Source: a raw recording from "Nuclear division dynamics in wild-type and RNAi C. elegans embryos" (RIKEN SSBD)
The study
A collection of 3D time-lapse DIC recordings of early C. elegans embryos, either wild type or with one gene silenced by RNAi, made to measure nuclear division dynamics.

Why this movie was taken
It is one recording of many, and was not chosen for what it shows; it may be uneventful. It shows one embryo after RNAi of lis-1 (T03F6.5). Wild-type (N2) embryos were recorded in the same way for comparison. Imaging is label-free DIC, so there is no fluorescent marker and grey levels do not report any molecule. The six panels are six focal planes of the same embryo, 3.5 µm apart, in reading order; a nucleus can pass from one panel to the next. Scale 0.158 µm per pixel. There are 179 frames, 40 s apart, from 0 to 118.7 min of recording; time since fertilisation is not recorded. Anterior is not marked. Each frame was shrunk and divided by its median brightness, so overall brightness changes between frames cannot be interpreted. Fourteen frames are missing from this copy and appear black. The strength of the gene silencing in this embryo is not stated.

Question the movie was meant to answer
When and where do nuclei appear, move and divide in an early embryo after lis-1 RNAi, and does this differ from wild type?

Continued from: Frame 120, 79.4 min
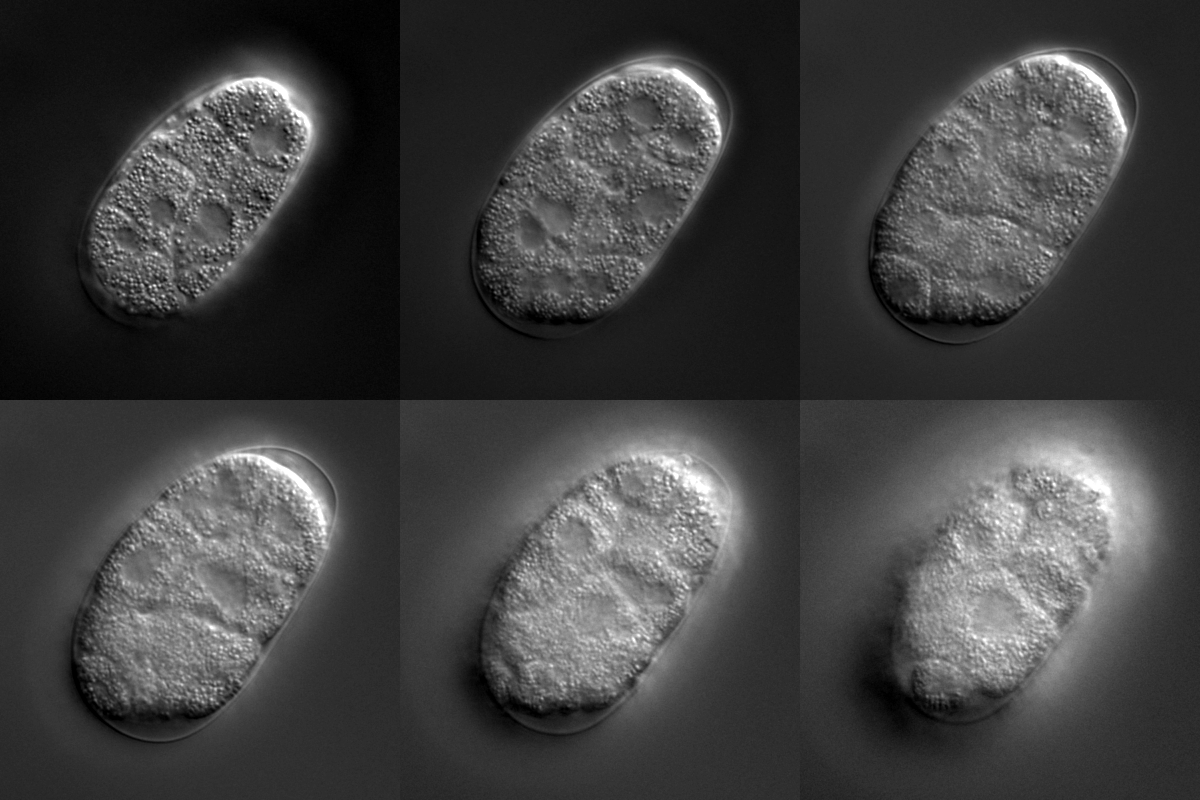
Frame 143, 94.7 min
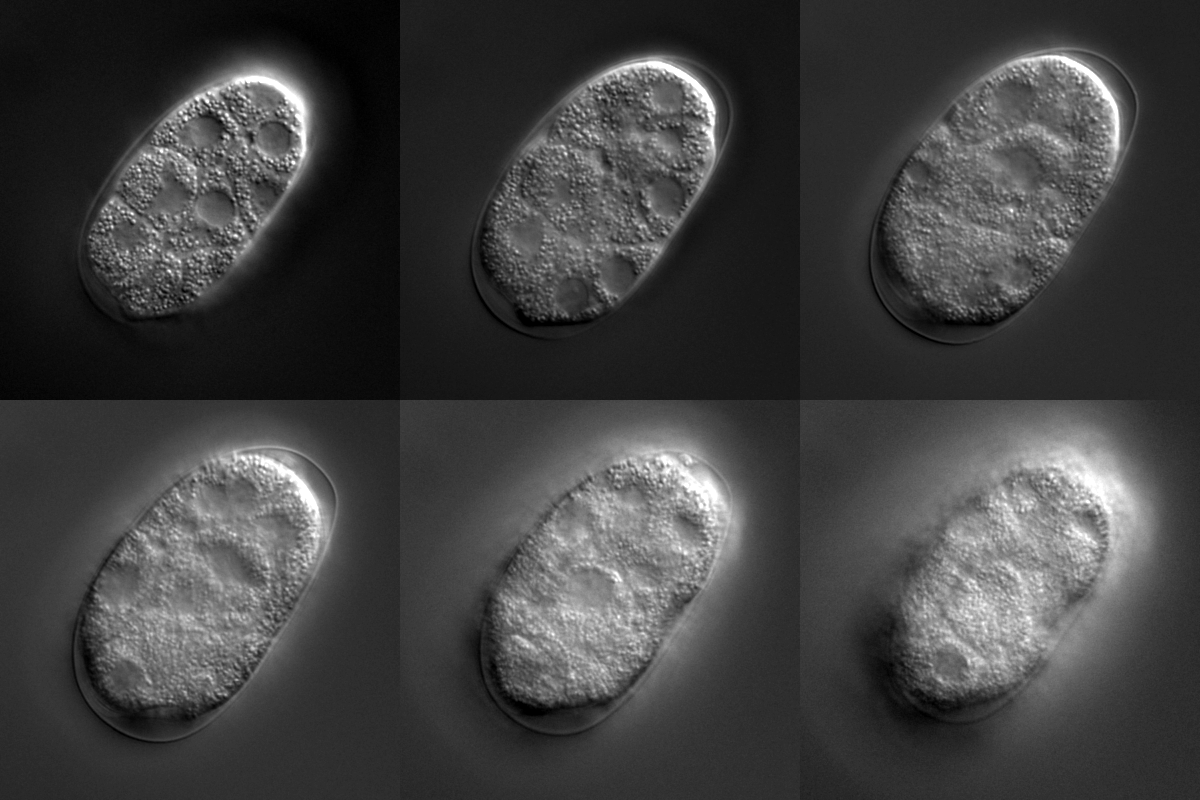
The AB-derived cells spend most of this interval in one long interphase, and the first of them are probably just approaching mitosis again. The nuclei in the upper planes swell and become smooth-edged from 82 to 89 min, while the anterior notches stay flattened, consistent with relaxed interphase cortices. At 94.7 min several remain round, but one large nucleus near mid-embryo has become ragged, as earlier ones did at envelope breakdown. That is about 18 min after their last mitosis, so slowing of the cycle is not yet shown for that cell.

The small cell at the posterior pole probably divides. It rounds up beside a cleft at 82.0 min, leaves that plane, and nuclei then appear at two deeper levels, fitting P3 making P4 and D, though one cell shifting in depth is possible.

The two large deep nuclei both move inward without breaking down. One is clearest in the deepest plane until about 83 min and in the next plane from then on; the other goes from the fourth to the third plane at about 87 min. Each remains round and smooth throughout, so mitosis does not explain the shift. A pair of probable sisters with a long interphase moving inward would fit Ea and Ep, which internalise in wild-type gastrulation, though lineage is unproven.

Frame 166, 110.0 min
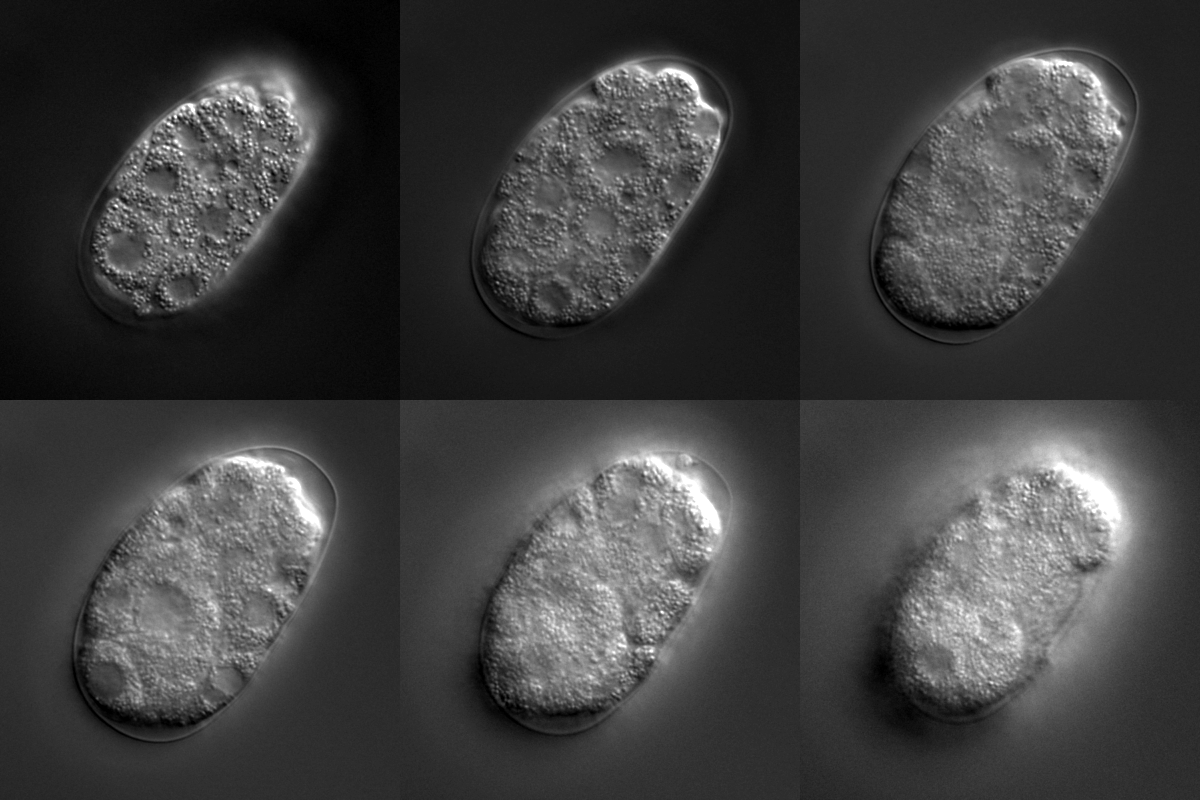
The AB-derived cells go through another mitosis, staggered rather than together, while the two large deep nuclei continue inward. At 100 min several AB-region nuclei are still round, including those along the flank in the second plane. By 104.7 min most of these have lost their outlines and the anterior surface begins to notch. By 110 min it bulges into distinct lobes, fitting rounding and furrowing, while nuclei toward the posterior end of the uppermost plane are already round and smooth-edged. Unequal chromosome or centrosome content could worsen this asynchrony, although wild-type sublineages also drift apart.

Neither deep nucleus visibly breaks down. One moves from the fifth plane to the fourth at about 103 min, and the other from the third to the second at about 106 min. A cleft on the deep flank widens from about 97 to 105 min and is shallower by 110 min. Shared prolonged interphase plus inward shift strengthens the E-lineage reading, since Ea and Ep ingress in wild type by apical constriction driven by actomyosin (PMC10081768). Cell rearrangement alone could mimic this, and myosin is not reported here.

A nucleus at the posterior pole also persists throughout, as expected of slow-cycling P4, though its lineage is unproven.

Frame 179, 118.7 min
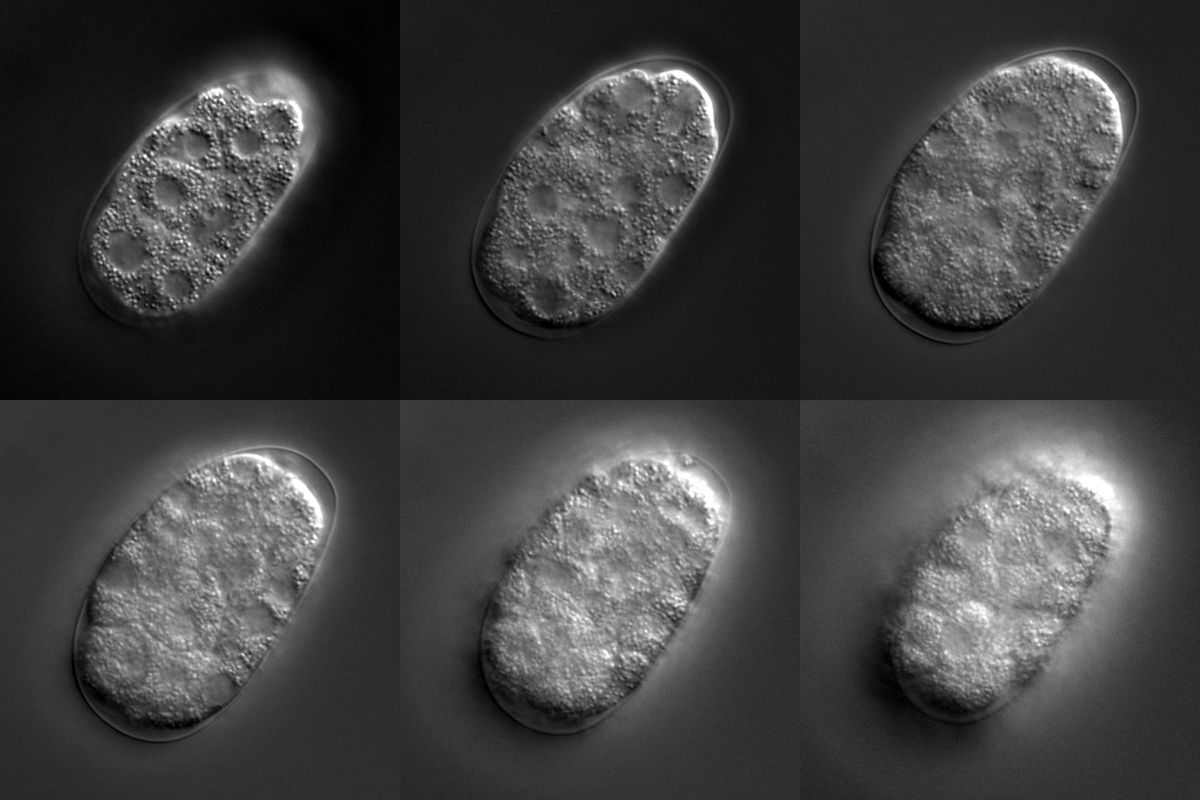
The AB-derived cells finish their staggered mitoses and return to interphase, while the two candidate E-lineage cells probably start dividing together. Between 112.7 and 118.7 min more smooth, round nuclei fill the anterior upper planes, and most anterior lobes flatten as cortices relax, although one cleft remains. New nuclei also appear in the deepest plane by 116 min.

The nucleus in the fourth plane is still clear at 110–111.4 min, but its outline is gone by about 112.7 min and does not return in that plane. The companion, now in the second to third plane, loses its outline by about 114 min. After roughly 40 min of shared interphase, breakdown within about a minute of each other fits sisters, and would match wild-type Ea and Ep, which divide after ingressing; a shift in depth could still explain either loss. The deep flank cleft is nearly closed over the same interval, as if neighbours had covered an ingressed cell.

The candidate P4 nucleus becomes less distinct near the end, perhaps through displacement, so its identity remains open. Overall, the recording ends with cycling and some morphogenetic movement continuing despite AB's probable early cytokinesis failure, which remains unproven as a lis-1 effect.

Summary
The early embryo couples a nuclear cycle to spindle-positioned cleavage. Dynein, with LIS-1 as cofactor, moves pronuclei and centrosomes and positions spindles, and microtubules then direct the actomyosin furrow. Here the zygote's two pronuclei are close together at 0 min, lose their envelopes by about 4 min, and the cell cleaves unequally by 7.3 min. The presumed AB furrows at 20.7 min and P1 at 22.7–23.3 min, giving a wild-type-like four-cell arrangement. AB's new boundary then opens between 24 and 29 min, so its cytokinesis probably fails and leaves three cells. Fused AB loses its nuclear outline at about 33 min and furrows at 38.7 min, and by about 41 min three AB-derived nuclei have re-formed. These enter mitosis at about 51–53 min, furrow at 55–57 min and give six nuclei by 64 min. Further AB-region mitoses follow at about 73–79 and 100–115 min. Posterior cells divide on separate schedules. Two deep nuclei, probably sisters born at about 67–70 min, stay in interphase until about 112–114 min and move inward two to three planes.

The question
Largely answered for the early divisions. Nuclear timing is clear early: the pronuclei (0–4 min), one nucleus per cell in AB and P1 (about 8–20 min), then AB dividing about two minutes before P1 (20.7–23.3 min). Unequal cleavage, the AB–P1 lag and longitudinal P1 division resemble the wild-type recordings. Penetrant lis-1 depletion blocks pronuclear migration and centrosome separation, whereas partial depletion leaves the pronuclei together (PMC5818066), so silencing is probably partial. Three differences stand out. P1's nuclear centre sits about 7 µm from the cell surface from 13.3 to 20.7 min, whereas in two wild-type embryos it approached only to about 9 µm and returned to about 12 µm before mitosis, and in two others it never came nearer than about 13 µm before breakdown. AB's furrow regresses. The next AB nuclear cycle takes about 16 min between envelope breakdowns, against roughly 13 to 15 min in four wild-type embryos, and ends with three nuclei. Pronuclear migration largely precedes the recording, centrosomes and chromosomes are unresolved, nuclei overlap in depth later, and attribution to lis-1 rests on one embryo.

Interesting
1. AB's furrow ingresses deeply, then probably regresses, while P1's holds. This could reflect a defective midzone or abscission in AB, perhaps from poor spindle organisation. Regression is likely; the cause is unknown. Image membrane, tubulin and a midzone marker such as ZEN-4 in many lis-1 and control RNAi embryos.

2. Fused AB divides ahead of its posterior neighbours yet slightly later than wild-type AB daughters, and makes three nuclei, which then become six. One failed cytokinesis followed by a single multipolar mitosis could produce this without later multipolar divisions; extra cortical notches could also come from weak dynein-dependent clearing of polar myosin (PMC7401816). The nuclear counts are fairly sure; spindle geometry is a guess. Test with histone, centrosome and myosin markers, tracking lineage.

3. Two deep nuclei share an interphase of roughly 40 min, move inward by about 7 and 10 µm, and lose their outlines within about a minute of each other, while a flank cleft opens (97–105 min) and then shallows. This would fit Ea and Ep ingression despite abnormal AB descendants. The movement is well supported; identity is inferred. Test with an end-1 or end-3 reporter plus myosin imaging.

